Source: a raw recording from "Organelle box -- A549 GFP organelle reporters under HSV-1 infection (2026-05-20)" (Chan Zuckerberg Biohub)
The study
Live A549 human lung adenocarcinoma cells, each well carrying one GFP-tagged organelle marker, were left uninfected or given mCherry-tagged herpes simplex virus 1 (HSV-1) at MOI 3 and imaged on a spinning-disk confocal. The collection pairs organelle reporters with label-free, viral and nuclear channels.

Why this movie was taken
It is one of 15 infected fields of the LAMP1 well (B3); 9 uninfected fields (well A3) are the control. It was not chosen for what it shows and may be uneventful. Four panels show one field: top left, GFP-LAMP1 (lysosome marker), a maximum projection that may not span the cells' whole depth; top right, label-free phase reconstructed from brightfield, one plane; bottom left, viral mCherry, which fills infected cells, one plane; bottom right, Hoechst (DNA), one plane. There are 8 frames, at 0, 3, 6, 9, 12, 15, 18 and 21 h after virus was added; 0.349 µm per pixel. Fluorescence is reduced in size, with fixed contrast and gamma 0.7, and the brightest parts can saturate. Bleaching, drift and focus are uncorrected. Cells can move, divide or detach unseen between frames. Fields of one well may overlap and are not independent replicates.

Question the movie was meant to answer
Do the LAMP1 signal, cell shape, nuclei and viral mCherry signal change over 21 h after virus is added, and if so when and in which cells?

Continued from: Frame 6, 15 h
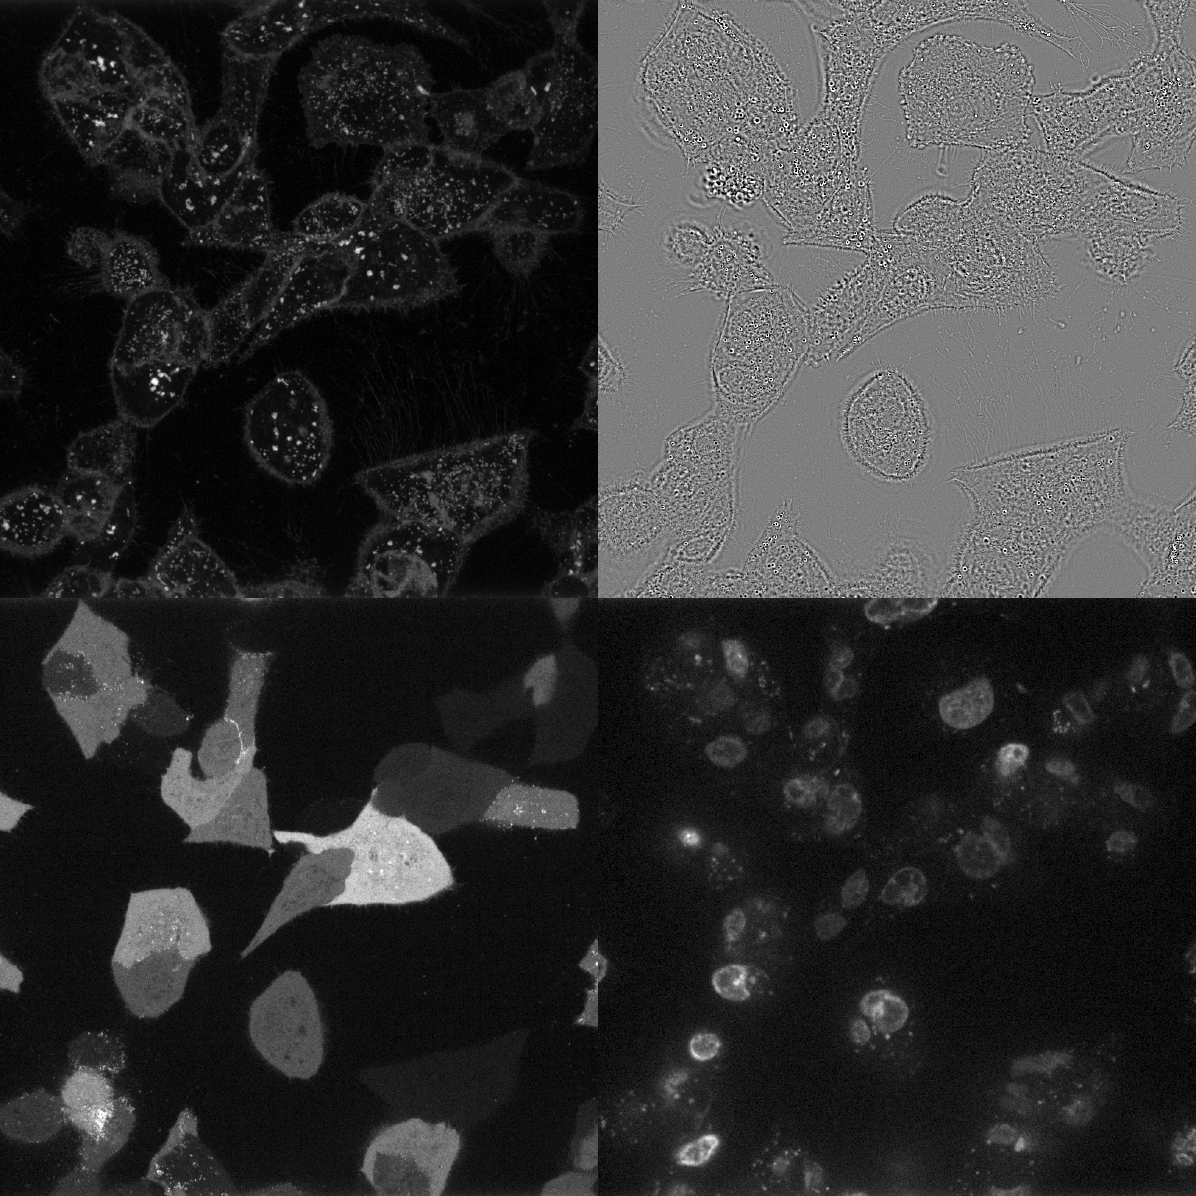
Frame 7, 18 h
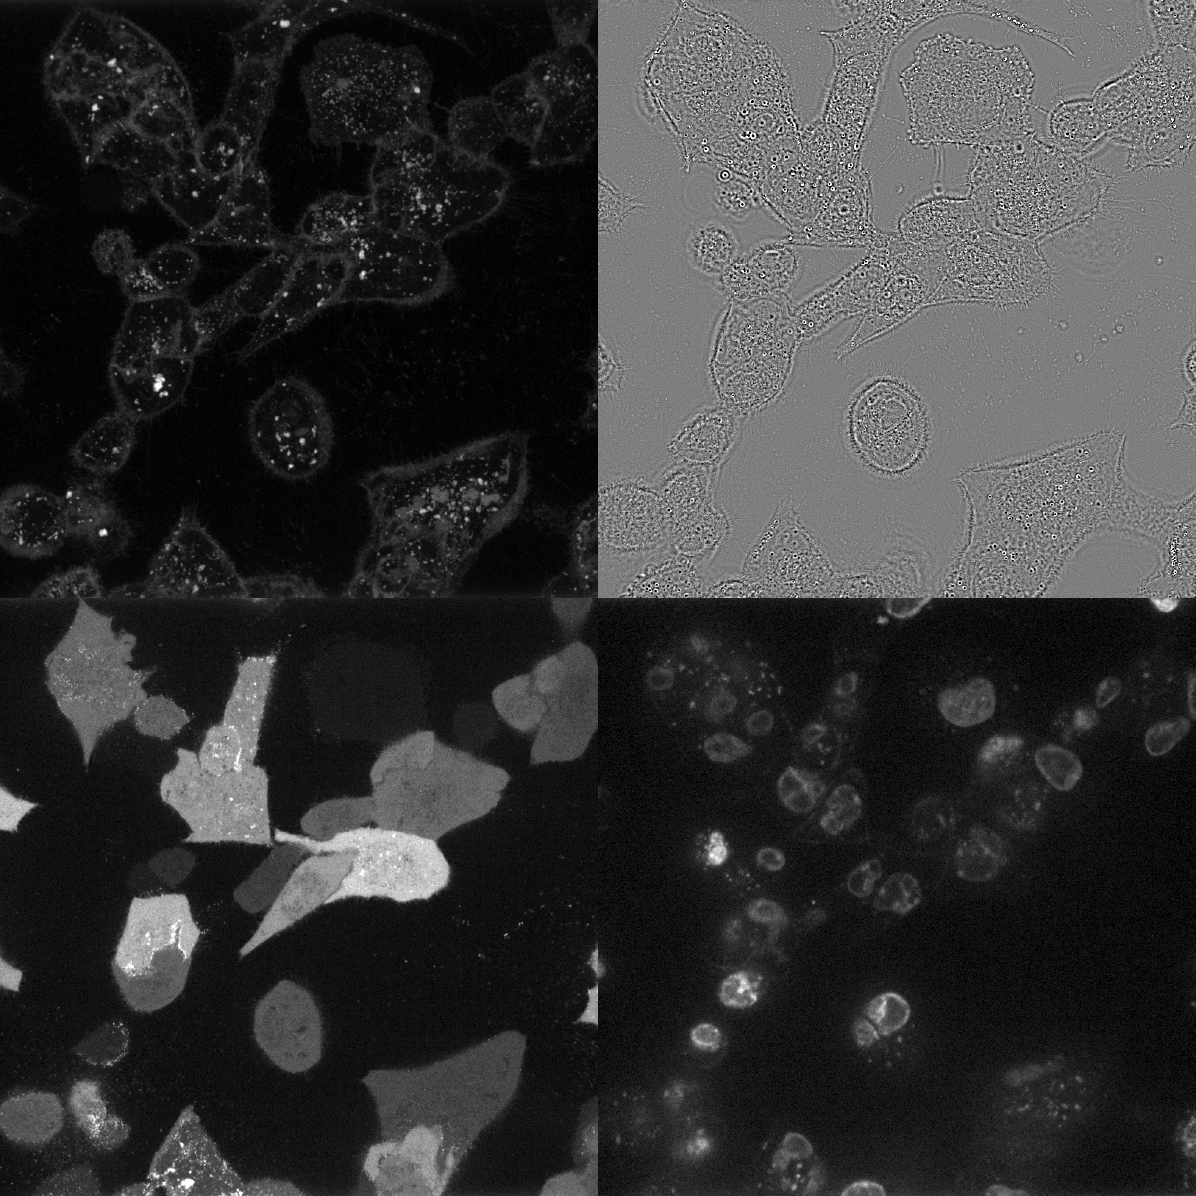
Late-responding cells are catching up, and lysosomal remodelling follows them in some. The lower-right cell, weakly mCherry-positive with mostly fine LAMP1 puncta at 15 h, is now several times brighter and holds large, clustered LAMP1 bodies; the cell above the brightest one changes similarly. The spread cell near the top only now shows faint mCherry and still has fine puncta and a textured nucleus. This order suggests that lysosomes fuse, swell or cluster as infection advances, but size does not simply follow reporter level: in the left-hand pair the dimmer cell carries the big LAMP1 clump, while its much brighter partner holds smaller bodies than at 15 h.

In the upper-left cluster, the boundary between two unequally labelled cells has vanished and their mCherry is now even. The oval inside a nearby cell, about half as bright as its host at 15 h, now matches it. HSV-1 glycoproteins can fuse cells, so cytoplasm may have mixed, but catch-up expression or cell overlap could look the same. The left-hand pair stays sharply unequal, with brighter reporter material at its contact.

The punctate mCherry-positive cell at right has left the focal plane, leaving only a blurred phase outline; it has probably rounded up or begun detaching.

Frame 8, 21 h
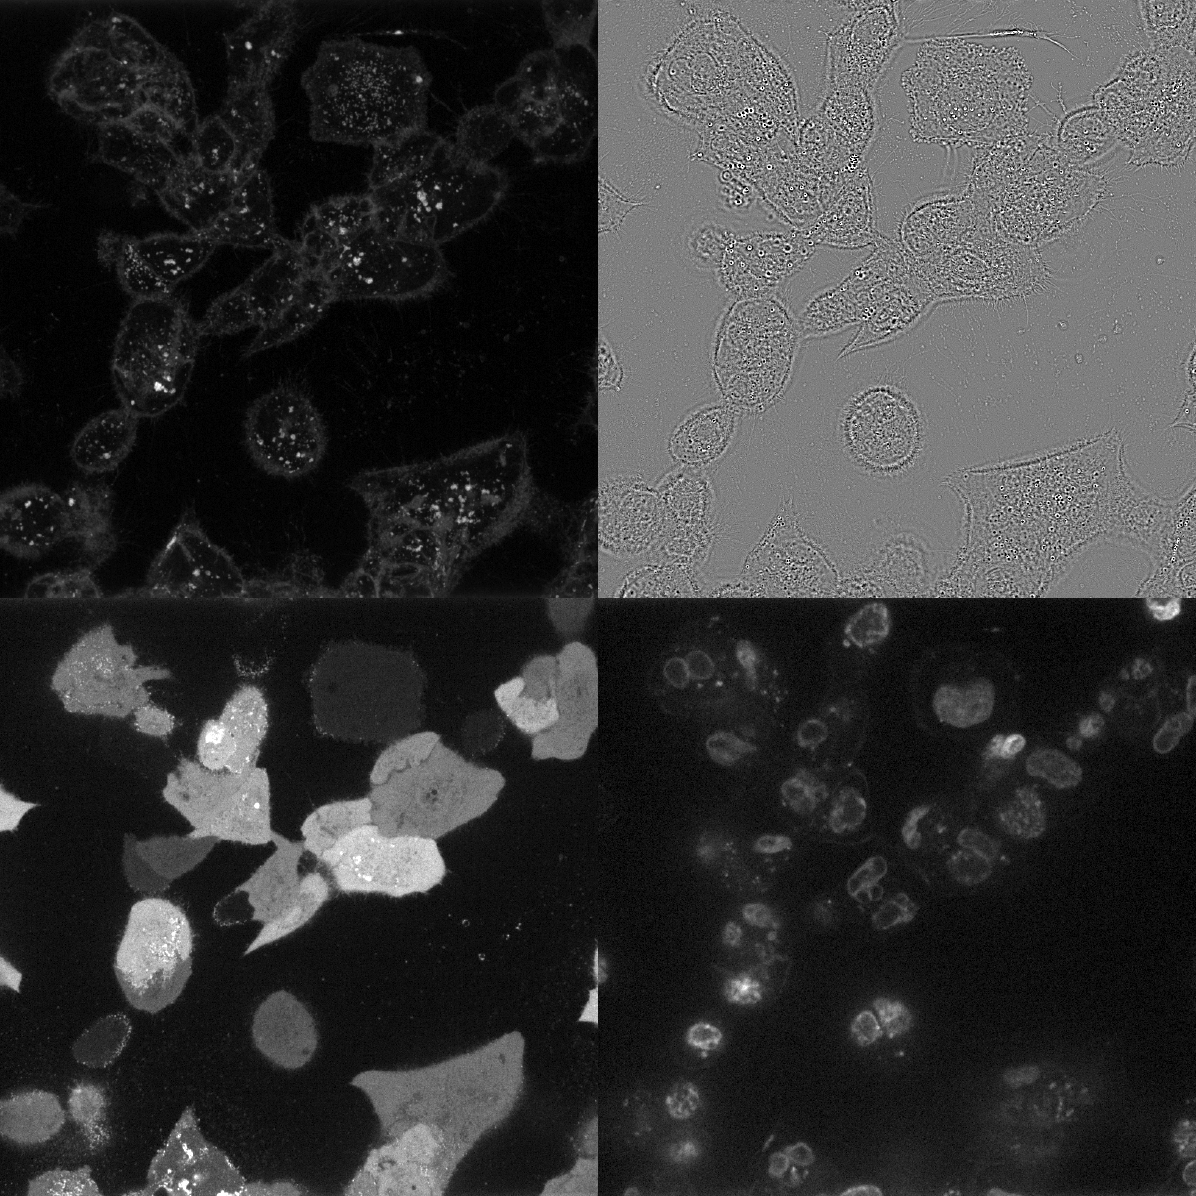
The infection keeps maturing unevenly. The lower-right cell, the paired cells left of centre and the cells beside the brightest one all gain mCherry, while the brightest cell has drawn in its long process and become compact.

The slow, spread cell near the top brightens a little, and its still-fine lysosomes now concentrate around the nucleus. This may be an early step before the large LAMP1 bodies seen in more advanced cells, though one interval cannot establish that. Its nucleus shows no clear rim.

Reporter puncta outline several weakly labelled or unlabelled cells, and an arc of them remains where the tall upper cell retracted. Released virus or shed membrane bound to cell surfaces is plausible; the reporter cannot distinguish them.

The 18 h suggestion of fusion now looks weaker: brightness steps again separate cells in the upper-left cluster, and the left-hand pair remains unequal as its contact line breaks into puncta. The isolated oval cell has rounded further, and its rimmed nucleus now looks clumpy, from chromatin change or altered focus.

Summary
HSV-1 delivers DNA to the nucleus and, in other work, expresses genes in a cascade while remodelling chromatin, cytoskeleton and membranes. Here a crowded A549 sheet with fine, dispersed LAMP1-positive lysosomes showed no mCherry at 0 h and at most a trace in one cell at 3 h. Viral reporter was weak but clear in two cells at 6 h, with at least three more near background, and reached about fifteen by 9 h and about twenty-five by 12 h, with late responders at 15–18 h. Infection therefore advanced asynchronously, as in other HSV-1 cultures (PMC5671993).

The sheet began opening at 6 h (about 1% bare) and had split into islands by 9 h (18%), reaching 47% by 21 h and leaving retraction fibres; several cells rounded. Uninfected fields instead closed their gaps. From 12 h, many positive cells had nuclei with peripheral DNA and dark interiors, consistent with replication compartments displacing chromatin, and nuclear sections were about half their starting area. Lysosomes persisted, but from 12–15 h many advanced cells held fewer and, in some, larger LAMP1 bodies; the lower-right cell followed by 18 h. By 21 h most remaining cells expressed reporter, at very different levels, and some nuclei looked clumpy.

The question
Largely answered for timing, partly for cause. mCherry clearly rises from 6 h onward, cell by cell, and stays at background in the uninfected fields examined. Cell shape changes strongly from 6 h. Two other infected fields also open up, while three uninfected fields become confluent, so retraction belongs to the infected well rather than to incubation or imaging. It still precedes detectable reporter in many cells, so undetected infection and an indirect response remain open, and the control well started less crowded. Nuclear rims appear mainly in positive cells at 12–21 h; the slow cell near the top keeps a textured nucleus. Single-plane focus and falling Hoechst, which also falls in controls, limit this.

LAMP1 changes from fine puncta to larger bodies in some advanced cells. The share of large LAMP1 objects roughly doubles in this field by 15 h and drops in two uninfected ones, but the rise is weaker or transient in two other infected fields. Whole-field LAMP1 falls to about 37% of its start while uninfected fields do not fall; lost cover explains much of this, and rounding and limited depth prevent a per-cell total.

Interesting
1. Reporter puncta trace cell contacts and outline weakly labelled or unlabelled cells at 15–21 h. Their overlap with LAMP1 is barely above chance, so most are probably not in lysosomes. HSV-1 particles are known on infected cell surfaces and at junctions (PMC9262197); shed membrane or debris would look the same. The pattern is clear, its identity uncertain. Capsid and glycoprotein staining without permeabilisation, or an entry-blocking antibody, would help.

2. Reporter settles at different ceilings. The isolated oval cell and the dimmer left-hand cell level off from 15 h at about a third of the brightest cell's plateau, despite rimmed nuclei and large LAMP1 bodies, while the late lower-right cell overtakes both by 21 h. Brightness may therefore be a poor measure of infection stage, perhaps because synthesis stalls. In other work progeny form only above a threshold of late viral protein (PMC12153267), so low-plateau cells might yield little virus. Moderate confidence, from few cells. Stage-specific viral protein staining after live tracking would test this.

3. Lysosomes may change in sequence: the slow upper cell gathers fine puncta around its nucleus at 21 h, whereas the lower-right cell gains large bodies between 15 and 18 h. Juxtanuclear lysosomes are reported in HSV-1-infected fibroblasts (PMC9262197). This could mean inward transport before fusion or swelling, but the bright left-hand cell keeps small bodies, so the path is not uniform. Low confidence. Frequent three-dimensional imaging with a pH probe, and acyclovir or dynein inhibition, would test it.

